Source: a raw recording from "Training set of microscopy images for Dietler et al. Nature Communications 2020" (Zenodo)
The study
The authors gathered phase-contrast images of live budding yeast (Saccharomyces cerevisiae, W303 background) to train YeaZ, a neural network that outlines individual cells. The collection was made to cover varied cells: normally growing, cell-cycle-arrested mutant and DNA-damaged, in glucose, galactose or raffinose.

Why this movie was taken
It is one training recording of many, not a designed experiment with a control. Its genotype, sugar, treatment and any stimulus times are not recorded. Per the paper's general methods, cells grew in a CellASIC microfluidic chip in synthetic complete medium and were imaged at 60x with an Orca-Flash4.0 camera. There is a single panel and one greyscale channel, phase contrast, with no fluorescent marker; bright rims around cells are optical halos. The field is the authors' crop of a larger image, 550 x 550 pixels at about 0.108 µm per pixel (inferred), so roughly 59 µm across. There are four frames, inferred to be in time order; the interval, its evenness and the real start and end times are unknown, so rates cannot be measured. Contrast is fixed across frames, and frames are not registered, so small shifts of the whole field may not be cell movement.
Question the movie can be used to ask: across the four frames, what, if anything, changes in the number, size, shape, budding and arrangement of the cells?

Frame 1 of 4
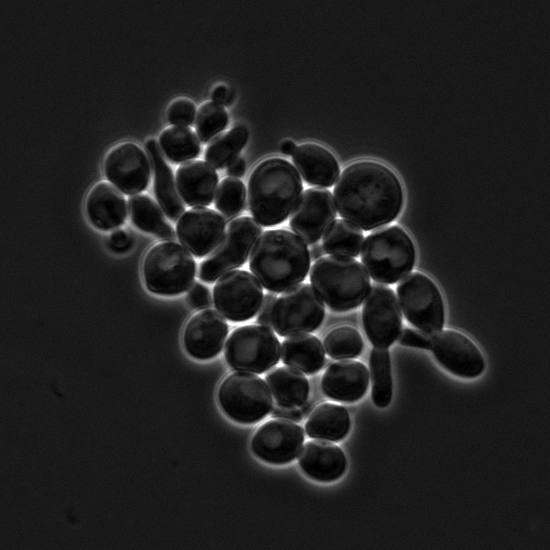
This is a single-layer colony of budding yeast, roughly forty cells pressed together in a microfluidic chamber. Each yeast cell divides by building a daughter at one site. Cdc42 marks that site, actin cables carry secretory vesicles to it, and a septin ring holds the neck. Normally the bud first extends at its tip, then mitotic Clb–Cdk1 activity switches growth to all sides and rounds it up. Bud size and shape therefore give a rough reading of the cell cycle, and the coming frames test whether buds enlarge, new ones appear and the colony spreads.

The colony is at mixed stages now: tiny buds sit on several edge cells, while many others show no clear bud. Cell size varies widely, with the largest round cells about 7 µm across, and pale areas inside many of them are probably vacuoles. Some cells are strikingly stretched. One at the lower edge carries a tube-like bud about 6 µm long, and others are club-shaped or curved. Such shapes suggest prolonged tip growth, as known when Clb–Cdk1 activation is delayed or septins are disturbed. Mutation, DNA damage, nutrient conditions or crowding could contribute, and one frame cannot separate them or show which cells are still growing.

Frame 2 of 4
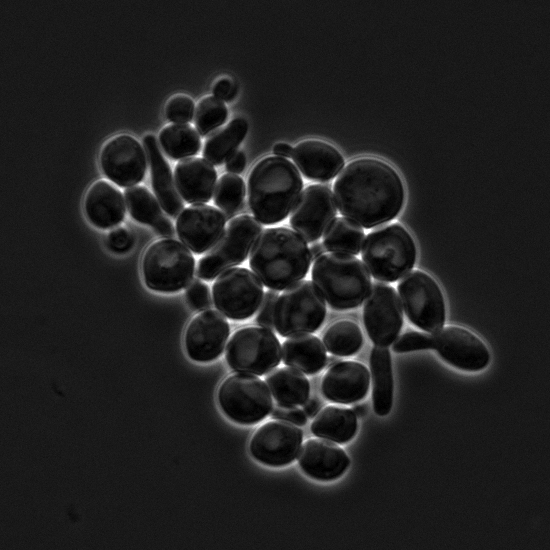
The colony is alive and puts its growth into buds and elongated cells, while large mothers hold nearly the same size. The tube-like bud at the lower edge lengthens by about 1 µm at an unchanged width near 2 µm, and the narrow bud on the neighbouring outermost oval cell also extends. On the far side of the colony, club- and rod-shaped cells lengthen slightly without widening. Lengthening without widening supports growth focused at the tip, probably because actin cables keep delivering vesicles to a Cdc42-rich cap and the switch to growth on all sides has not yet come. Why it is delayed remains unknown.

Other cells are at earlier stages. The lowest cell, smoothly rounded before, now comes to a slight point at its outer end, possibly the start of a bud. The small bud on the upper-edge oval cell has become longer. Near the lower end, one cell gains a small dark protrusion beside the tube-like bud, probably a new bud; a dim body already on its inner side grows darker and larger, which could be growth or a focus change. That cell shifts outward by about 0.7 µm, as growth between neighbours would do. The pale compartments, probably vacuoles, look different in several cells, which could be remodelling or a focus change. No separation of mother and daughter is evident.

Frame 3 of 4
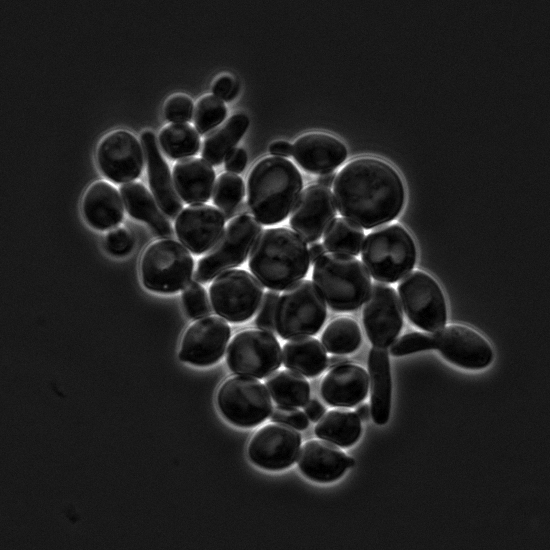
The colony is still starting new buds. The slight point on the lowest cell has grown into a small nub, and a round cell on the left edge has become lemon-shaped with a small point facing open space. These are most likely emerging buds: in budding yeast, G1 Cln–Cdk1 activity promotes Cdc42 clustering, and secretion and local wall remodelling then push out a tip. The point alone cannot exclude another kind of polarized outgrowth.

The dark protrusions near the lower end are clearer, which strengthens their reading as buds. The tube-like bud gains about 0.8 µm without widening, and the club- and rod-shaped cells lengthen by about half a micrometre each, so their growth still appears tip-focused. On the left, a bud joined to its mother by a visible neck lengthens toward the lemon-shaped cell and thickens slightly, probably helping to displace that cell outward by about 0.6 µm.

The upper-edge oval cell also moves outward, by about 0.7 µm, and a dim new body shows in the gap beneath it. It could be a bud growing there and pushing, or a body coming into focus as the gap opens. Large mothers barely change size, and no clear separation is seen.

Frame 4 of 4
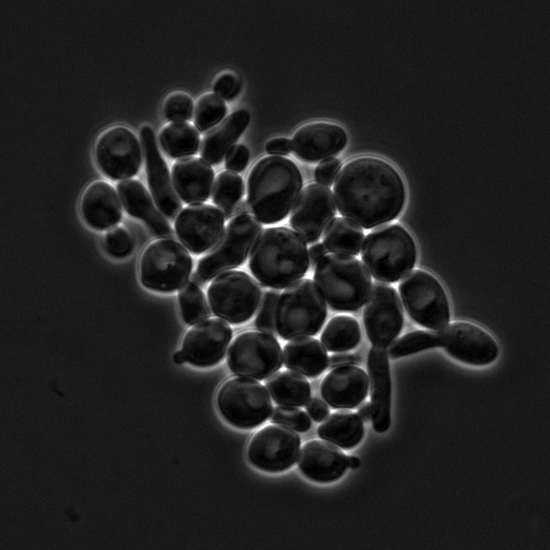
The two outgrowths seen last time are now clearly buds: the points on the lemon-shaped cell and on the lowest cell have become small rounded knobs with narrow necks. This supports bud emergence over another kind of polarized outgrowth. A septin collar probably restricts each neck while secretion enlarges the bud beyond it.

Bud growth also differs between cells. The tube-like bud gains about another 1 µm at constant width, so its growth still appears tip-focused, and the club- and rod-shaped cells across the colony go on lengthening in the same way. The necked bud on the left lengthens a little and widens by about 0.2 µm, as expected if some of its growth is spreading around the surface.

Growing buds probably push the colony outward. The dim body beneath the upper-edge oval cell darkens and enlarges, which strengthens its reading as a bud, and that cell shifts outward by a further 1.2 µm or so. The outermost oval cell also moves out as its bud lengthens against neighbours. Near the lower end, the outer of the two dark protrusions now reaches the side of the tube-like bud. Large mothers keep nearly the same size, and no separation is evident, so expansion here comes mainly from buds and elongated cells. The cause of the elongated shapes remains unresolved.

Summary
Budding yeast grow by directing secretion to one site on the cell surface. There, Cdc42 and actin-guided vesicles push out a bud, and a septin ring normally holds its neck. In this colony most of the growth goes into buds and elongated cells, while large mothers keep nearly the same size. In frame 1 roughly forty cells are at mixed stages, some of them unusually elongated. From frames 1 to 4 a tube-like bud at the lower edge lengthens from about 6 to 9 µm at a constant width near 2 µm, which suggests persistent tip growth. Two club-shaped cells and a rod-shaped one across the colony also lengthen, by roughly 1 to 1.5 µm each, without clear widening. The lowest cell becomes slightly pointed in frame 2, carries a nub in frame 3 and a necked knob in frame 4; a left-edge cell forms a point in frame 3 and a knob in frame 4. Small protrusions near the lower end darken in frame 2 and are clearer in frame 3. By frame 4 a necked bud on the left has both lengthened and widened. Cells at the edge move outward, probably pushed by growing buds. The interval is unknown, so these changes have an order but no rates.

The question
The movie answers this partly. Budding clearly changes: existing buds enlarge across frames 1 to 4, and two new buds emerge, on the lowest cell from frame 2 and on the left-edge cell from frame 3. Other small bodies appear or become clearer in frames 2 to 4, but focus and crowding leave their origin less certain. Visible bodies therefore increase, but no mother and daughter clearly separate, so completed divisions cannot be counted. Elongated buds and cells lengthen, large mothers barely change, and the colony spreads modestly: edge cells shift by up to about 2 µm without large-scale rearrangement. The cause of the elongation, and whether this growth is normal for the strain, cannot be determined without genotype, conditions or a control.

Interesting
First, tube-like and rounder buds grow side by side. Cells may differ in when they switch from tip growth to growth on all sides, perhaps through delayed Clb–Cdk1 activation or a morphogenesis checkpoint; in other yeast work, septin-related defects give long buds through Swe1 (PMC3184947). The shape difference is clear, the cause a guess. Imaging Cdc42, septin and nuclear markers, with and without Swe1, would test it.

Second, the narrow bud of the outermost oval cell presses against its neighbours as it lengthens, and its mother moves outward by over 1 µm. Turgor-driven bud growth may generate the push. I am moderately sure, since crowding elsewhere could contribute; tracking isolated pairs, or pausing growth, would help.

Third, the body beneath the upper-edge oval cell, dim in frame 3 and distinct in frame 4, has no certain mother. The oval cell already bears a bud, so a second would suggest disturbed polarity, but a bud from the very large neighbour or the cell below seems likelier. Confidence is low; z-stacks with a septin marker would identify the neck.

